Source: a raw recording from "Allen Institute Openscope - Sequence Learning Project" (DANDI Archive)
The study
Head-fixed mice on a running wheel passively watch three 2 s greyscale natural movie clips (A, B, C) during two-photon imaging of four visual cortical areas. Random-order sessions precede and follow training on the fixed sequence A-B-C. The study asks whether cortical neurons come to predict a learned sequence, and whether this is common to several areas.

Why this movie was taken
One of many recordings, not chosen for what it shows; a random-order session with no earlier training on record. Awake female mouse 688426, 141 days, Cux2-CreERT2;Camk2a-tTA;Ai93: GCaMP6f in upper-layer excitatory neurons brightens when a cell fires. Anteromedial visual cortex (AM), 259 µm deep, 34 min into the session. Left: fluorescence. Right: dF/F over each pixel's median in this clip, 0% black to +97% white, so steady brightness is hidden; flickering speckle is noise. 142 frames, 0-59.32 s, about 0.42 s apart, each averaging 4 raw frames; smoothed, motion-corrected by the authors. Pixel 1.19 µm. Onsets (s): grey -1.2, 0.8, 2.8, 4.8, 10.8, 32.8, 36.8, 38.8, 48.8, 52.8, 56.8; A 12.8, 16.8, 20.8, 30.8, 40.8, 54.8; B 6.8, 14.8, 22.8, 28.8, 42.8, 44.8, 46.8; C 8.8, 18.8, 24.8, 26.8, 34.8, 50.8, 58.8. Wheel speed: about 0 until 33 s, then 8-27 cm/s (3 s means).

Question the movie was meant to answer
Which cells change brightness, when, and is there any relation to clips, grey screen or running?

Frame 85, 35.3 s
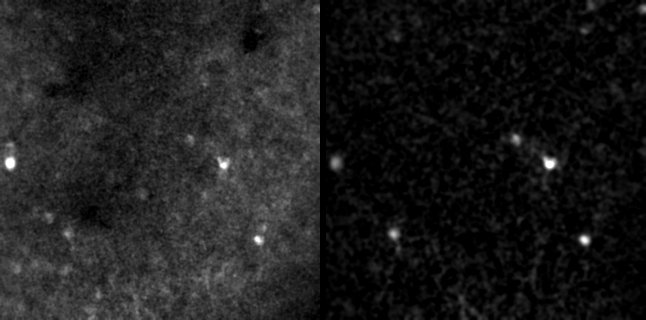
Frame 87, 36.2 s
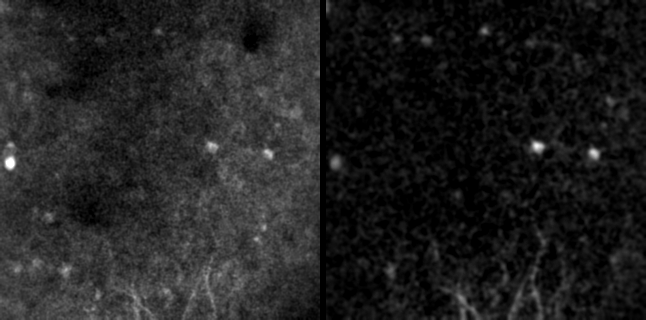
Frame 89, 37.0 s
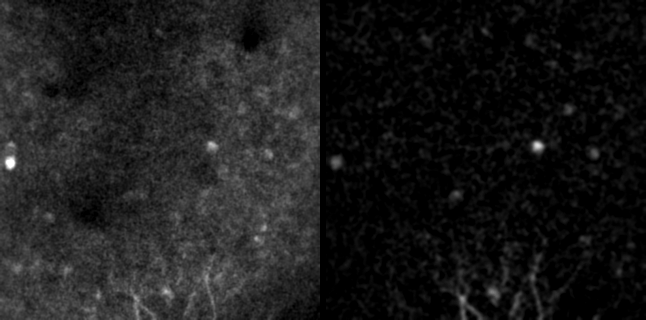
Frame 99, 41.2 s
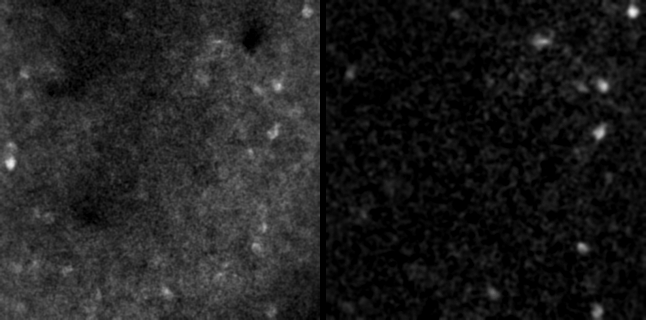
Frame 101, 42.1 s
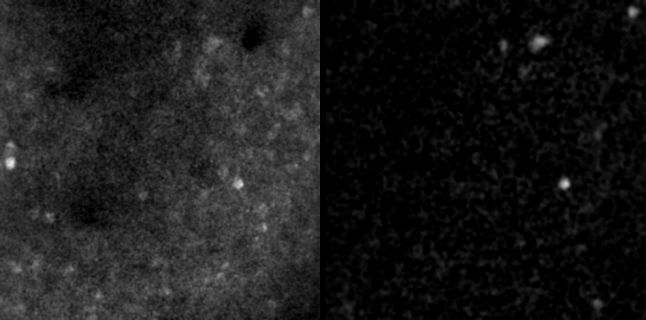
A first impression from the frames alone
The candidate C cell may need C preceded by grey, because its context changed together with running. Seen: this soma fires at 35.3, 51.3-51.7 and 59.3 s, each time about 0.5 s after C onset, and per the notes in no A or B. Derived from the onset list: all three running Cs followed grey (32.8 to 34.8, 48.8 to 50.8, 56.8 to 58.8 s), while all four resting Cs (8.8, 18.8, 24.8, 26.8 s), in which it was silent, followed another clip. Running and the preceding stimulus are therefore fully confounded for this cell. A conjunctive response to C after grey is as well supported as C with running, and matters for a study of sequence context. The other grey-to-clip onsets (6.8, 12.8, 40.8, 54.8 s) did not drive it, so grey-to-clip change alone is not enough.

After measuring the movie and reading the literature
One cell's clip response: running or preceding grey?
One mouse visual-cortex cell answered film clip C in three of seven showings, exactly those in which the mouse was running and the clip followed a grey screen; because the two changed together, this one-minute recording cannot tell which of them mattered, if either did.

The deciding comparison cannot be made in this excerpt: no C follows a clip during running and none follows grey at rest. What follows is therefore a confirmed observation with an unresolved cause.

The cell is real: a small soma with two short processes, about 11 µm above a separate soma. With neuropil subtraction it fires about half a second after clip C in 3 of 7 trials, at 35.3, 51.3-51.7 and 59.3 s (z 18-27), and stays at noise in the four earlier ones. None of 13 A or B presentations drives it, including two grey-to-A onsets during running. Two details were missed: a small extra event at 49.2 s, after B gave way to grey, and the neighbour's own firing in a resting C. Movement, neuropil and the neighbour do not explain the responses, and averaging or smoothing could not produce them; but choosing this one minute, with one change from rest to running, does produce the confound.

A second of 105 ROIs fired in the same three presentations, so a small group changed, not one cell alone.

Other movies give indirect evidence. In a mouse that ran throughout (LM, after training), the four strongest C cells responded in 4 of 4 clip-preceded Cs. Responses were 1.0 to 2.5 times larger after grey, with a pooled p from 0.014 to 0.17 depending on which cells are included. Grey thus probably enlarges such responses there, but is not required. In a resting mouse no grey advantage appeared, with few usable cells.

The same AM field was found a week later in training, where every C follows B. The target fired in 0 of 10 Cs, although an event of its earlier size would have stood at about z 30. That fits a need for grey, but equally a response lost through time, training or depth. A partner cell fired in 3 of 3 running and 0 of 7 resting Cs there, favouring running; yet in the main movie it also responded late in one resting C, and its strong early peak came only after grey.

I rate a state-dependent C cell, perhaps boosted by grey, at 45%; a joint need for grey and running at 20%; grey alone at 10%; slow change or unreliability at 25%. The reader's warning about confounding is right; 'as well supported' holds for this cell taken alone, but strict grey dependence is not favoured by the other cells. The nearest paper opened, PMC13082715, already reports stimulus-specific effects of locomotion; PMC10849505 examines sequence context in V1. Sorting the session's C trials by predecessor and running would settle it.

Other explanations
(1) Grey before C AND running both required: about 20%. For: 3/3 against 0/4; target silent in 3 of 3 running C-after-B trials a week later, a well-powered silence. Against: 0 of 10 Cs of any kind there, so loss of the response over 7 days, training or depth explains it equally; the partner's peak had also fallen to 0.35; strong C cells of rec_16015596 were not gated. (2) Grey before C regardless of running: about 10%. For: the same perfect split (1/35 by chance). Against: at constant rest in rec_16015292, 4 grey-C against 5 clip-C trials gave no grey advantage (p=0.23, 3 ROIs; p 0.29-0.82 over thresholds, with the average reversed for 9 ROIs). (3) Slow change over the minute, gaze or pupil change, or an unreliable sparse cell: about 25%. All running Cs are also the latest of the seven; eye data are not available here; only 3 trials; no response in the later session. (4) Artefact (neighbour bleed-through, movement, neuropil): under 1%.

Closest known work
Nearest, opened: PMC13082715, Allen Brain Observatory, locomotion selectively changes responses to specific stimuli and not only overall gain. Same: a running-dependent, stimulus-specific response. Different: tuning curves, not clips crossed with the preceding item. PMC8967903 (opened): AM contains cells positively and negatively tuned to running, net negative during stimuli, with more reliable responses. PMC9481246 (opened): similarity of natural-movie responses depends on behavioural state. PMC10849505 (opened): V1 layer 2/3 grating sequences; looks for cells firing to an element only in one sequence context, and traces context decoding partly to slow change over the session. PMC8397750 (opened): movie episodes vary in gain over weeks, a reason for silence 7 days later. PMC8873261, PMC10724159 (abstracts only): adaptation to stimulation history in mouse V1. Left as new: only one more AM cell, with an unresolved confound.

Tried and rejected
Neighbour contamination and movement; time since last C (18.8 s rules it out); a general grey-to-clip onset response (0 of 4 controls). Registering rec_16015364 and rec_16015292 to the main field failed as expected (0.18), a negative control for the 0.70 match. Strict run-gating of the partner cell was dropped after its late resting response was seen. Apparent strict grey-gating in rec_16015596 at z>5 in a short window became graded with the full window. The grey advantage there weakened to p 0.11-0.17 when weak ROIs were included. Processing: each frame averages 4 raw frames and is smoothed, which cannot create trial-specific somatic events with the same shape in three trials, but the 0.42 s sampling limits latency claims; the dF/F panel was not used for amplitudes; the 59 s excerpt itself creates the confound, because it contains one rest-to-run change and no counterbalanced C.

